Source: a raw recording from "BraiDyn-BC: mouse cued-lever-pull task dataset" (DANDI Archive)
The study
25 water-restricted, head-fixed mice were trained over 15 sessions to pull a lever with the right forelimb within 1 s of a tone and hold it for a water drop. The collection was made to relate cortex-wide activity to movement and to changes in behaviour during learning.

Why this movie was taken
It is one unselected excerpt of many, from training day 7 of 15 (42 of 97 trials rewarded). Female VGluT1-Cre::Ai162 mouse VG1-GC#130, awake, GCaMP6s in excitatory neurons, dorsal cortex imaged through the intact skull; population signal, not single cells. Olfactory bulbs top, visual cortex bottom, left hemisphere left. Left panel: blue-excited fluorescence, fixed contrast. Right panel: blue minus violet dF/F, brighter = more active, against each pixel's 25th percentile in the clip, -6.6% to +22.9%; some blood-flow signal remains on vessels. 199 frames, 0-59.4 s, about 0.3 s each (9 raw frames averaged, blurring fast events). Scale not recorded. Tones with successful pulls: 3.9, 22.5, 40.7 s; water: 4.8, 22.9, 40.9 s. Longest pulls: 4.7-11.9, 22.8-27.9, 40.8-46.3 s; shorter pulls and licks also occur between trials. Behaviour is logged, not shown.

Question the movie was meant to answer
Does activity across the dorsal cortex change around tones, pulls, licks and water, and if so where and when?

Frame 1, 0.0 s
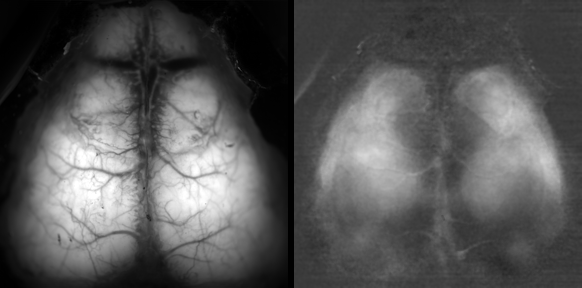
The dorsal cortex of an awake, head-fixed mouse is seen through the intact skull, from the frontal motor areas behind the olfactory bulbs, through the somatosensory areas, to retrosplenial cortex at the midline and visual cortex at the back. Excitatory neurons carry GCaMP6s. When they spike, calcium enters and the sensor brightens, then decays over roughly a second, so each patch reports the summed activity of many cell bodies, dendrites and axons. Pial vessels and the midline sinus absorb light, and their faint traces in the dF/F are probably leftover blood-volume signal.

The mouse, midway through training, must turn a tone into a right-forelimb pull. That should engage auditory, motor and somatosensory circuits, with the left hemisphere driving and sensing the right limb, while licking recruits orofacial areas on both sides.

The cortex is not silent now, although the first rewarded tone is 3.9 s away. Anterolateral frontal cortex, the lateral sensory band and the more central somatosensory territory stand above their low-activity reference in both hemispheres, whereas medial frontal, retrosplenial and much of visual cortex sit nearer to it. A lever contact at 0.0 s and a lick contact at 0.1 s are logged, so this roughly symmetrical, sensorimotor-weighted pattern probably belongs to a movement already under way, partly carried by lingering calcium.

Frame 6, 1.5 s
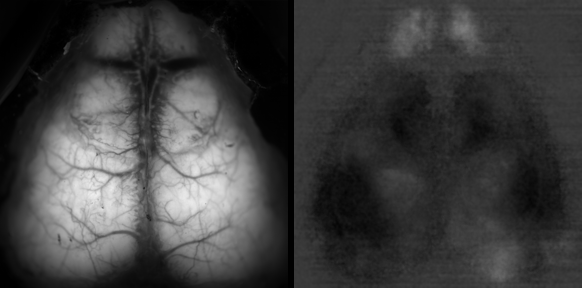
The sensorimotor cortex finishes one bout of activity and falls quiet before any tone. Somatosensory cortex first brightens further in both hemispheres, most clearly on the right, by 0.3-0.6 s, so neurons there were still being recruited and lingering calcium alone cannot explain the opening pattern. Anterolateral frontal cortex is already fading by 0.6 s, the lateral sensory band follows, and the more medial somatosensory territory, probably limb and trunk, holds a faint signal longest. This order would suit a movement ending, with motor drive stopping before sensory feedback, though the movement itself is not shown.

The olfactory bulbs switch on together at 0.6 s and are still active at 1.5 s, probably VGluT1-expressing mitral and tufted cells responding to a sniff or odour. By then, posterolateral and medial frontal cortex lie below their reference, reflecting reduced firing or imperfectly corrected blood volume. A small patch of right visual cortex brightens alone, unlike the general decline.

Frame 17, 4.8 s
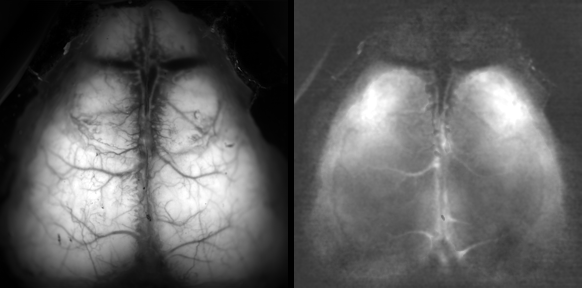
Anterolateral frontal cortex switches on within one frame in both hemispheres, before the water and before the first logged lick. The tone alone leaves little trace: at 4.2 s, after it, frontal signal is only about 1%, below the faint 3% already present at 3.6 s. The 4.5 s frame, which should span the pull (4.7 s), is already at 17%, and 4.8 s reaches 22%. Water comes at 4.8 s and licking at 5.1 s, so this drive cannot start as a response to either; preparing and launching the pull fits better. The near symmetry argues against a purely right-forelimb command and suggests bilateral posture or preparation to lick. Forelimb and lateral sensory cortex rise in the same frame but less, and hindlimb and trunk cortex only by 4.8 s. Bright vessels, midline sinus and off-brain edges mean imperfect correction adds to the global rise.

Beforehand, medial frontal and retrosplenial cortex rise together at 2.1 s and peak at 2.4 s with visual cortex joining, while somatosensory cortex sinks. Body movement is low then, so quiet waiting fits. The olfactory bulbs dip at 1.8 s, peak at 2.7 s, then fall below reference by 4.2 s, possibly because sniffing changed.

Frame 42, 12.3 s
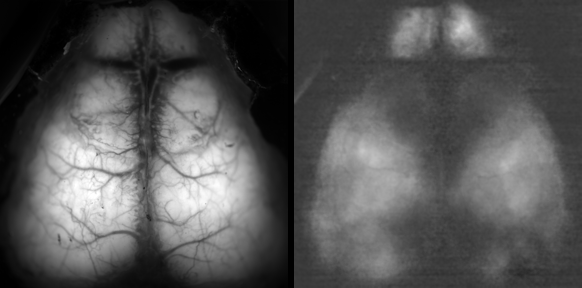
While the mouse holds the lever (4.7-11.9 s), activity shifts from frontal to somatosensory cortex. Anterolateral frontal cortex halves by 6.0 s and is low by 7.2 s, as licking (5.1-7.1 s) stops, then rises again to about 11% at 9.6-9.9 s during the second lick bout (8.3-11.2 s). So its drive is strongest at the start but is renewed within the hold, perhaps with licking. The lateral sensory band peaks at 5.7 s, just after the first licks, as orofacial sensation would predict.

Limb and trunk somatosensory cortex is active by 6.0 s and remains so through 12.3 s. This outlasts GCaMP6s decay, so neurons must keep firing. Body movement is about twice its session average from 6 to 12 s, so feedback from a moving, licking animal probably contributes as well as the hold itself.

A compact focus, perhaps forelimb cortex, is strong on both sides at 8.4-9.6 s, then fades faster on the left, leaving the right one brighter at 11.1 s, ipsilateral to the pulling limb. Holding alone therefore does not explain it. It is weaker at 12.3 s, after release.

The olfactory bulbs reactivate by 6.0 s and peak around 8.4 s, when visual cortex also rises, mainly on the left. The vessel brightening has largely faded by 6.0 s, whereas the cortical activity persists, so much of the vessel signal was transient artefact.

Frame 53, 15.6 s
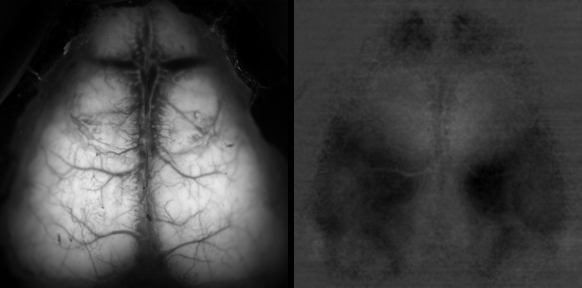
After the lever is released, the cortex leaves its sensorimotor state and activity passes to posterior and then midline areas. Somatosensory neurons quieten in stages: the lateral sensory territory drops below reference on both sides by 13.5 s, while medial limb and trunk cortex still holds a fading signal, as if feedback from different body parts ends separately.

Visual and posterolateral cortex rises meanwhile, brightest on the left at 13.8 s, just after a brief lever contact (13.6 s), and more even by 14.4 s. At 15.0 s medial frontal and retrosplenial cortex light up together beside the midline within one frame while limb cortex is near rest, repeating the 2.4 s pairing. These areas are interconnected in mice, and body movement between 14 and 16 s is only a fifth of the session average, so joint recruitment during quiet waiting is plausible. It is brief: only faint medial activity remains at 15.6 s, when somatosensory cortex is deeply below reference, perhaps partly through uncorrected blood volume.

The olfactory bulbs stay active until 14.7 s, then collapse to below reference by 15.6 s, probably because sniffing or odour input changed.

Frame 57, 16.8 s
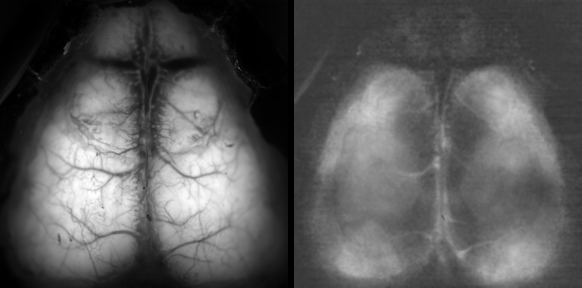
The cortex swings from deep quiet into a bilateral movement state with no tone or reward, the next tone being 22.5 s. At 15.9 s the medial frontal signal has nearly gone and visual cortex has joined somatosensory cortex below reference. Anterolateral frontal cortex then rises on both sides by 16.2 s. By 16.8 s the lateral sensory band, central somatosensory areas and visual cortex are active too, while medial frontal and retrosplenial cortex stay relatively low, the reverse of the 15.0 s pairing.

A self-initiated pull (16.5-16.9 s) and licking (from 16.5 s) are logged, so frontal cortex is active by the frame before either registers, as a motor command should be. The 4.8 s frontal pattern therefore needs neither cue nor water. Arousal may lift visual cortex. Posterolateral somatosensory cortex lags on the right, so recruitment is not uniform.

The midline sinus and its tributaries brighten by 16.2 s, peak at 16.5 s and fade while cortex still brightens. This is too abrupt for activity-driven blood flow and comes with movement onset. Less venous blood over the brain could cause it, as activity-independent GFP also brightens when mice start to run (PMC12119086). The olfactory bulbs recover only by 16.8 s.

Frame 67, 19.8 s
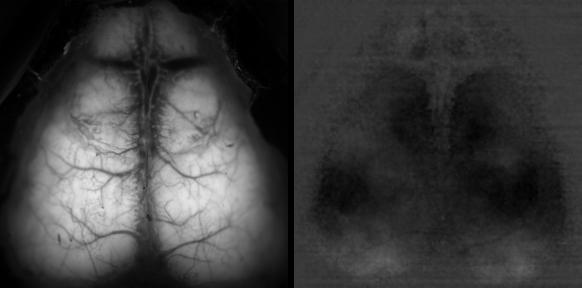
The self-paced bout runs its course, passing from frontal drive to body sensation and then to widespread quiet, all before the 22.5 s tone. The mouse licks until 17.4 s and touches or pulls the lever again at 17.2 and 17.8-18.6 s. Anterolateral frontal cortex weakens from about 17.4 s, while a focus in the presumed forelimb region, with neighbouring limb and trunk cortex, lights up on both sides by 17.4 s. The focus is somewhat stronger on the left at 18.3 s, during the longer pull, as an unrewarded right-forelimb movement should produce. The frontal-then-somatosensory order repeats the rewarded trial, so it probably follows movement rather than reward. Posterolateral cortex, lagging on the right earlier, fills in by 18.3 s.

The olfactory bulbs peak later, at 18.9 s, then fall to near reference by 19.8 s, suggesting separate control by sniffing or odour.

Cortical activity falls once the lever is released (18.6 s), and by 19.8 s only visual cortex keeps a faint signal; medial frontal and lateral somatosensory cortex are lowest. So broad and rapid a fall suggests that firing stopped, with residual blood-volume signal probably deepening it. The sinus fades, with small returns at 17.4 and 18.0 s beside the later lever movements, so it follows movement rather than cortical activity.

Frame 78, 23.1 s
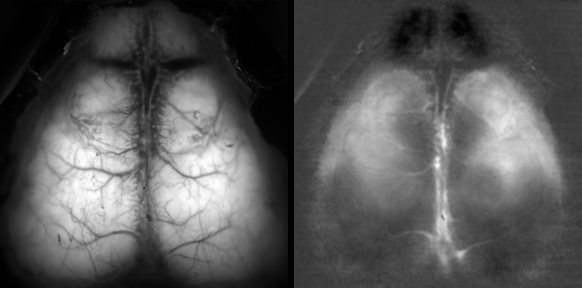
The cortex passes from quiet into the midline state, then abruptly into the second rewarded pull. Visual cortex and, faintly, the olfactory bulbs are active at 20.4 s. From 21.0 to 21.9 s medial frontal and retrosplenial cortex rise weakly together while limb and trunk somatosensory and much of visual cortex sink and the bulbs fall deeply below reference. This third appearance of the pairing, again before a movement bout, comes when body movement is at its lowest (a tenth of the session average), which strengthens the quiet-waiting reading.

By 22.5 s anterolateral frontal, forelimb and lateral cortex rise diffusely on both sides, retrosplenial cortex rises too, and the sinus flares. This coincides with the tone and comes before the logged pull (22.8 s), water (22.9 s) and first lick (23.1 s), but 0.3 s averaging leaves hearing, preparation and early movement unresolved. By 23.1 s frontal and central somatosensory cortex are strongly active, the latter more on the right, ipsilateral to the pulling limb, so the licking now starting, or posture, probably contributes. Medial frontal cortex stays relatively low, and the bulbs remain suppressed, so activation is not brain-wide.

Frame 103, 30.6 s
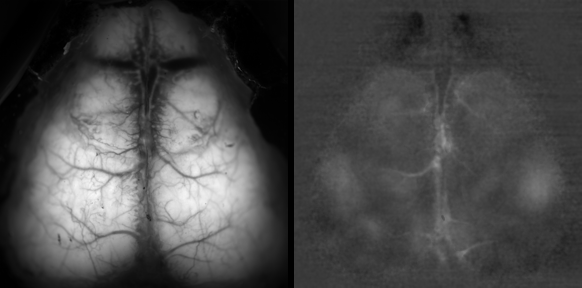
The second hold repeats the shift from frontal drive to body sensation, then ends in a possible whisker-area phase. By 24.3 s anterolateral frontal cortex has fallen to less than half although licking runs on to 26.8 s, so it marks the start of action more than each lick. Limb and trunk somatosensory cortex stays active on both sides through 27.0 s, well beyond GCaMP6s decay, so firing continues while body movement is about twice average. The presumed forelimb focus climbs from 26.1 s and stays high in both hemispheres at 27.0 s, before release (27.9 s), again arguing for bilateral posture or grip adjustment rather than right-limb feedback alone.

By 28.2 s, just after release, frontal cortex is near rest, but posterolateral somatosensory cortex, probably barrel cortex and low at 24.3-25.5 s, has filled in as the olfactory bulbs pass their 27.9 s peak. Rodents often couple sniffing with whisking, which could explain both. By 29.4 s most cortex has quietened, with visual and lateral frontal areas below reference.

At 30.6 s posterolateral patches return, stronger on the right, while the bulbs are suppressed, so the two are not locked together. Frontal cortex and the sinus also begin to brighten, as the next lever movement starts (30.7 s).

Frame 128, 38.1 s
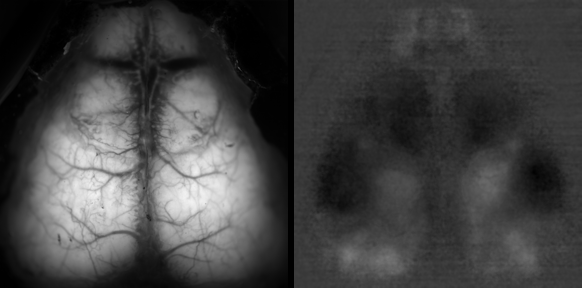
The cortex runs two self-paced movement bouts with no tone or reward, separated by deep quiet. Lever pulls at 30.7-31.0 and 31.4-31.6 s with licks start the first. Frontal, limb and visual cortex rise almost together at 30.6-30.9 s, without a clear frontal lead, and by 31.8 s limb, trunk and visual cortex are strongly active on both sides and the lateral band weakly, while medial frontal and retrosplenial cortex stay low. Anterolateral frontal cortex reaches only about 6%, against 22% in the first rewarded trial, perhaps because these pulls are short and bring no reward.

The first bout fades by 33.0 s, leaving the olfactory bulbs and visual cortex active; visual activity then persists on the left alone to about 34 s. By 34.2 s most other cortex is well below reference, especially right lateral somatosensory cortex. Firing has probably dropped, with delayed blood volume deepening the dip. Midline areas are low too, so quiet does not always bring the medial frontal–retrosplenial pairing.

A pull and licks at 34.9-35.2 s bring limb and trunk cortex back to about 16% by 35.4 s, and it is still active at 36.9 s after another lever contact (36.7 s). By 38.1 s it keeps a weak signal, as does visual cortex, while presumed barrel and frontal cortex are suppressed. The bulbs are brighter late in each bout (33.0, 36.9 s), suggesting that sniffing follows or outlasts the movement.

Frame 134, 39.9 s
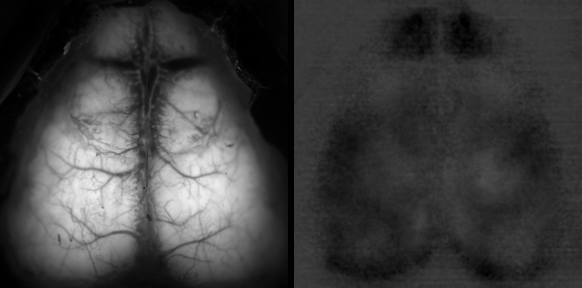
The cortex settles into quiet before the 40.7 s tone, its areas going quiet one after another. Limb and trunk somatosensory neurons lose their remaining signal by 38.7 s. Left visual cortex is faint by then, but a compact right visual patch stays active until about 39.0 s and fades by 39.6 s. Such one-sided persistence suggests local visual input or spontaneous activity rather than arousal alone, which should affect both sides.

Presumed barrel cortex is lowest at 38.4–38.7 s, then climbs to near reference by 39.6 s, slightly higher on the right, before dipping again. Weak renewed firing or recovering blood volume could explain this. The olfactory bulbs do the opposite, dropping below reference by 38.7 s and deepest at 39.3 s, so sniffing or odour drive probably changed independently of cortex.

At 39.9 s faint signal remains in right limb cortex and beside the midline in retrosplenial cortex. Medial frontal cortex does not clearly join it, so the midline pairing is not a fixed prelude to a trial.

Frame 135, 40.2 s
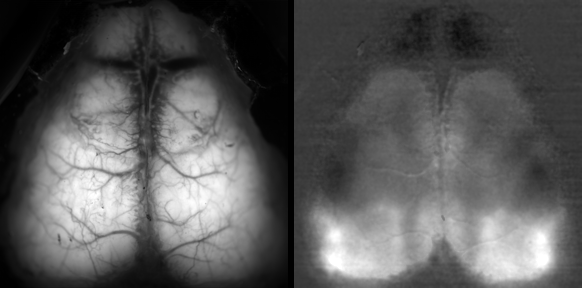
Visual cortex ends the quiet abruptly: excitatory neurons in both hemispheres fire together between 39.9 and 40.2 s, before the logged tone at 40.7 s. Signal in posterior cortex jumps by about 20%, peaks in matching lateral foci, probably lateral visual areas, and stops sharply at the somatosensory border. Retrosplenial cortex joins almost as strongly (14%), medial frontal and limb cortex weakly (5-6%), and anterolateral frontal cortex only slightly. Presumed barrel cortex stays low and the olfactory bulbs suppressed.

Earlier bouts did not begin in visual cortex, so this is not the usual movement pattern, although the early limb rise and a brightening sinus, which accompanied earlier pulls, suggest that movement is also starting. So fast, near-symmetrical a rise suggests shared visual input, such as a light change or eye movement, or a spontaneous bilateral event; neither is logged. The same mouse showed similar bilateral visual bursts in a session the day before, some more than 2 s from any tone, so a recurring internal or eye-related event is more likely than a response to the cue. The lateral foci may lie near auditory cortex, but the tone comes later and earlier tones left no such pattern.

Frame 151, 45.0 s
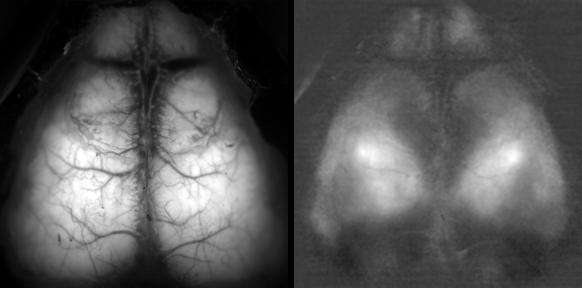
The third rewarded trial repeats the shift from broad movement drive to sustained body sensation, this time with an early left bias. Forelimb, limb and frontal cortex rise steeply by 40.5 s, alongside the strongest sinus flare, while the posterior burst persists. The pull is logged at 40.8 s, only 0.1 s after the tone, and limb cortex was rising before it, so the mouse was probably already moving. By 41.1 s anterolateral frontal, lateral and central somatosensory cortex fire on both sides, while medial frontal cortex falls back. The presumed forelimb focus is stronger on the left through 44.1 s, as expected for a right-limb pull and unlike the second trial.

Frontal cortex fades by 42.6 s although licking (41.0-45.4 s) continues, but limb and trunk cortex keeps firing, with body movement about twice average. By 45.0 s the right focus has caught up and both are strong, about 1 s before release (46.3 s). The foci also rose on both sides shortly before the second release, so grip adjustment or preparation to let go is plausible.

Visual cortex falls below reference from 42.6 s, first and deepest on the right. Reduced firing, or delayed blood volume after its 40.2 s burst, could explain this. The olfactory bulbs recover from 41.7 s, probably with renewed sniffing.

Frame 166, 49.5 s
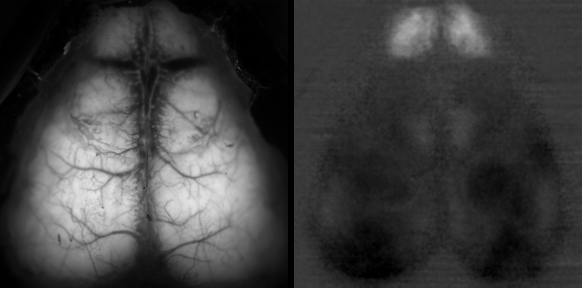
Letting go of the lever (46.3 s) ends the limb-driven state. The presumed forelimb foci are strong on both sides at 45.6 s, still high at 46.2 s and much weaker by 46.5 s. Since GCaMP6s decays over roughly a second, firing probably dropped at or just before release, and licking has also stopped (45.4 s). This fits grip adjustment better than feedback from a freed limb.

The olfactory bulbs, faint at 45.6 s, surge by 46.5 s and peak near 47.4-47.7 s, as presumed barrel and visual cortex become the most active cortex. This repeats the bulb-and-whisker phase after the second release and supports a shift to sniffing and whisking.

At 48.0 s the sinus flares slightly, then frontal, limb and trunk cortex rise together by 48.6 s with lateral visual foci, while medial frontal cortex stays low. An unrewarded pull (48.0-48.5 s) and licks (48.1-48.4 s) are logged, so this brief bout is self-paced movement.

As it ends, medial frontal and retrosplenial cortex show a faint pair of patches at 49.2 s. By 49.5 s nearly all cortex is suppressed, visual cortex most, with only the medial frontal patches remaining. The bulbs are strongly active again, so their drive is independent of cortical quiet.

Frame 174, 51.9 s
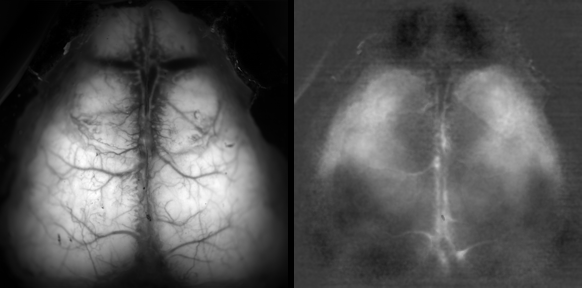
The cortex passes from its deepest quiet through the midline state into another self-paced pull with no tone logged. Nearly all cortex is below reference at 49.8 s and lowest at 50.1 s; so widespread a dip is probably reduced firing plus uncorrected blood volume. Medial frontal and retrosplenial neurons then become active together, from 50.4 s, clearly by 51.0 s, and most strongly at 51.3 s (about 9 and 13%), while limb and trunk somatosensory cortex stays low, most on the right. Visual cortex partly recovers, more on the right.

The pull is logged at 51.4 s, so the pairing builds during stillness and peaks as movement begins. In other lever-pulling mice, body movements also lessen and cortical activity dips in the seconds before self-initiated pulls (PMC9671502), so the state may mark waiting or preparation.

By 51.6 s anterolateral frontal and lateral sensory cortex are active on both sides, and stronger at 51.9 s, when a lick is logged. Medial frontal and retrosplenial signals recede as presumed barrel cortex stays low. The olfactory bulbs fade from 50.1 s to below reference by 51.9 s, probably with altered sniffing. The sinus flare again comes with movement onset, probably through a change in venous blood volume.

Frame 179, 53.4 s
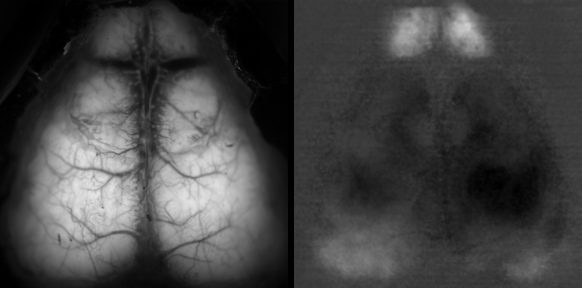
The movement bout sweeps backward across the cortex and collapses within about 1.5 s, without the sustained limb phase of the rewarded holds. The pull ends at 52.2 s and the only licks are at 51.9-52.0 s. Anterolateral frontal neurons are past their 51.9 s peak and begin to fall at 52.2 s. The lateral sensory band and the presumed forelimb focus peak next, at 52.5 s, on both sides, by when visual cortex has joined; it peaks at 52.8 s, more strongly on the left. Motor drive followed by touch and proprioceptive feedback from a short pull, with rising arousal, would give this order. The fall to 53.1 s is fast for GCaMP6s, so firing probably dropped sharply after 52.5 s. Only visual cortex stays active at 53.4 s, mostly on the left, while limb and trunk cortex is lowest, deepest on the right.

The olfactory bulbs switch from suppressed at 52.2 s to active at 52.5 s and stay strong as cortex quietens, again outlasting the bout, probably with sniffing. Presumed barrel cortex rises to about 10% in that same 52.5 s frame but is back at reference by 53.4 s, so any whisking linked to the sniffing is brief. The sinus flare is gone by 52.2 s while cortex is still strongly active, so it does not simply follow firing.

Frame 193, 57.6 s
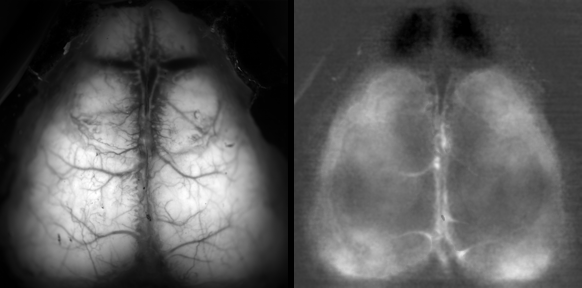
The cortex runs two more self-paced bouts separated by quiet, with no logged tone. At 54.0 s almost all cortex sinks below reference, deepest in somatosensory cortex, probably from reduced firing plus uncorrected blood volume. A pull follows (54.1-54.6 s) with a lick contact at 54.5 s. By 54.9 s limb, trunk, lateral sensory and visual neurons are active on both sides, with retrosplenial cortex near rest and medial frontal cortex low. By 55.5 s activity is mainly visual and posterolateral, and by 56.1 s it is gone, so this bout also lacks a sustained limb phase. It brings hardly any sinus flare, so the flare is not a fixed part of every pull.

At 57.0 s limb and trunk somatosensory cortex is suppressed, while the midline areas are only faintly raised, weak support for the pre-movement pairing. Frontal cortex rises at 57.3 s, with the next pull and licks (both from 57.2 s), and by 57.6 s anterolateral frontal, lateral sensory and visual cortex fire together, with the sinus flare. The olfactory bulbs, active at 54.9 s, are deeply suppressed by 57.0 s, as at the 51.9 s onset. Pulls since 48.0 s recur roughly every 3 s, each with licking, so the rhythm of these bouts is that of repeated unrewarded attempts.

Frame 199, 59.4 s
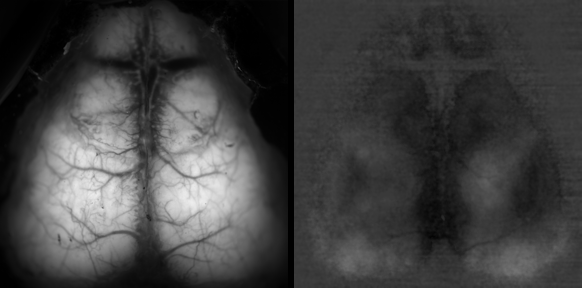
The last bout, with no logged tone, passes from frontal drive to visual and then body areas before the cortex falls quiet. The mouse pulls until 58.0 s, licks until 57.9 s and pulls again at 58.3-58.6 s. Anterolateral frontal and lateral sensory neurons stay active at 57.9 s, visual cortex peaks on both sides at 58.2 s, and limb and trunk somatosensory cortex is strongest by 58.5–58.8 s as frontal cortex fades. This order again suits movement followed by touch and proprioceptive feedback, probably with arousal raising visual activity.

Once the lever is released most areas drop between 58.8 and 59.1 s, many by about half in one frame, quicker than GCaMP6s decay alone readily explains, so uncorrected blood volume probably adds to reduced firing. Right limb or trunk cortex outlasts the left, perhaps reflecting left-body feedback or a posture shift. By 59.4 s only it and visual cortex keep weak signal, while retrosplenial cortex is deeply low, so this quiet has not brought the midline pairing.

The olfactory bulbs recover from suppression, peak at 58.8 s and fade, again late in a bout, probably with sniffing. The sinus flare fades by 58.2 s while cortex remains active.

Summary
The excitatory neurons of the dorsal cortex move between a few bilateral states, which GCaMP6s reports as summed calcium. In movement bouts, anterolateral frontal and lateral sensory cortex usually rise with or just before the pull. Limb and trunk somatosensory neurons rise with them, then outlast them, probably carrying touch and proprioceptive feedback. In all three rewarded trials frontal drive fades within about 2 s, while somatosensory firing lasts through most of the hold and falls around or after release; in the third, visual and retrosplenial cortex fire first. Shorter versions come with self-paced, unrewarded pulls and licks (16.8, 31.8, 35.4, 48.6, 51.9, 54.9 and 57.6 s), so movement rather than tone or reward dominates. Limb activity closely follows body movement (correlation about 0.9 across 2 s averages).

Between bouts, much of the cortex drops below reference (15.9, 34.2 and, deepest, 50.1 s), probably through reduced firing plus uncorrected blood volume. Medial frontal and retrosplenial cortex sometimes rise together then (2.4, 15.0, 21.6 and 51.3 s). The olfactory bulbs follow their own schedule, strong at 49.5 s when cortex is quiet. By 59.4 s only right limb or trunk and visual cortex keep weak signal.

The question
Partly answered. Activity clearly changes around pulls: frontal and lateral cortex rise on both sides (by 4.5, 22.5 and 40.5 s), then limb and trunk cortex stays active during holding and licking (6.0–12.3, 24.3–27.0, 42.6–45.0 s). A left forelimb bias is clear only early in the third trial (to 44.1 s). Release brings declining limb activity, clearest at 46.5 s.

The first tone alone evokes little by 4.2 s. The rise at 22.5 s could reflect hearing, preparation or early movement. The third pull follows its tone by only 0.1 s, after cortex is already active. In the first two trials frontal cortex rises before the water and first lick (5.1, 23.1 s), so neither starts it. Frontal activity rises again with the second lick bout at 8.3–11.2 s, but falls during continued licking in the other trials. A separate water response cannot be isolated, since water follows the pull by 0.1 s. One clip cannot show learning.

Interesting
1. Medial frontal and retrosplenial cortex rise together while limb cortex is low and the body nearly still (15.0, 21.6, 50.4–51.3 s), usually before a pull, but not in every quiet period (38.1–39.9 s). This could mark waiting or movement preparation. Mice elsewhere also move less before self-initiated pulls (PMC9671502). Confidence: moderate that the pairing is real, low on its meaning. Test: align many trials to video-scored stillness and movement onset, then silence either area.

2. The olfactory bulbs often peak late in bouts (18.9, 36.9, 58.8 s) and again during cortical quiet (49.5 s). Sniffing or odour could drive mitral and tufted cells separately from cortex. Confidence: high for the dissociation, low for its cause. Test: record respiration and control odour, with a GFP mouse to check for artefact.

3. Visual and retrosplenial cortex fire on both sides at 40.2 s, before the 40.7 s tone, respecting area borders. The same mouse shows similar visual bursts in a session the day before, some more than 2 s from any tone. This could be a light change, eye movement or spontaneous event. Confidence: fairly high that it is neural, low on its cause. Test: record pupils and ambient light, and repeat in darkness.

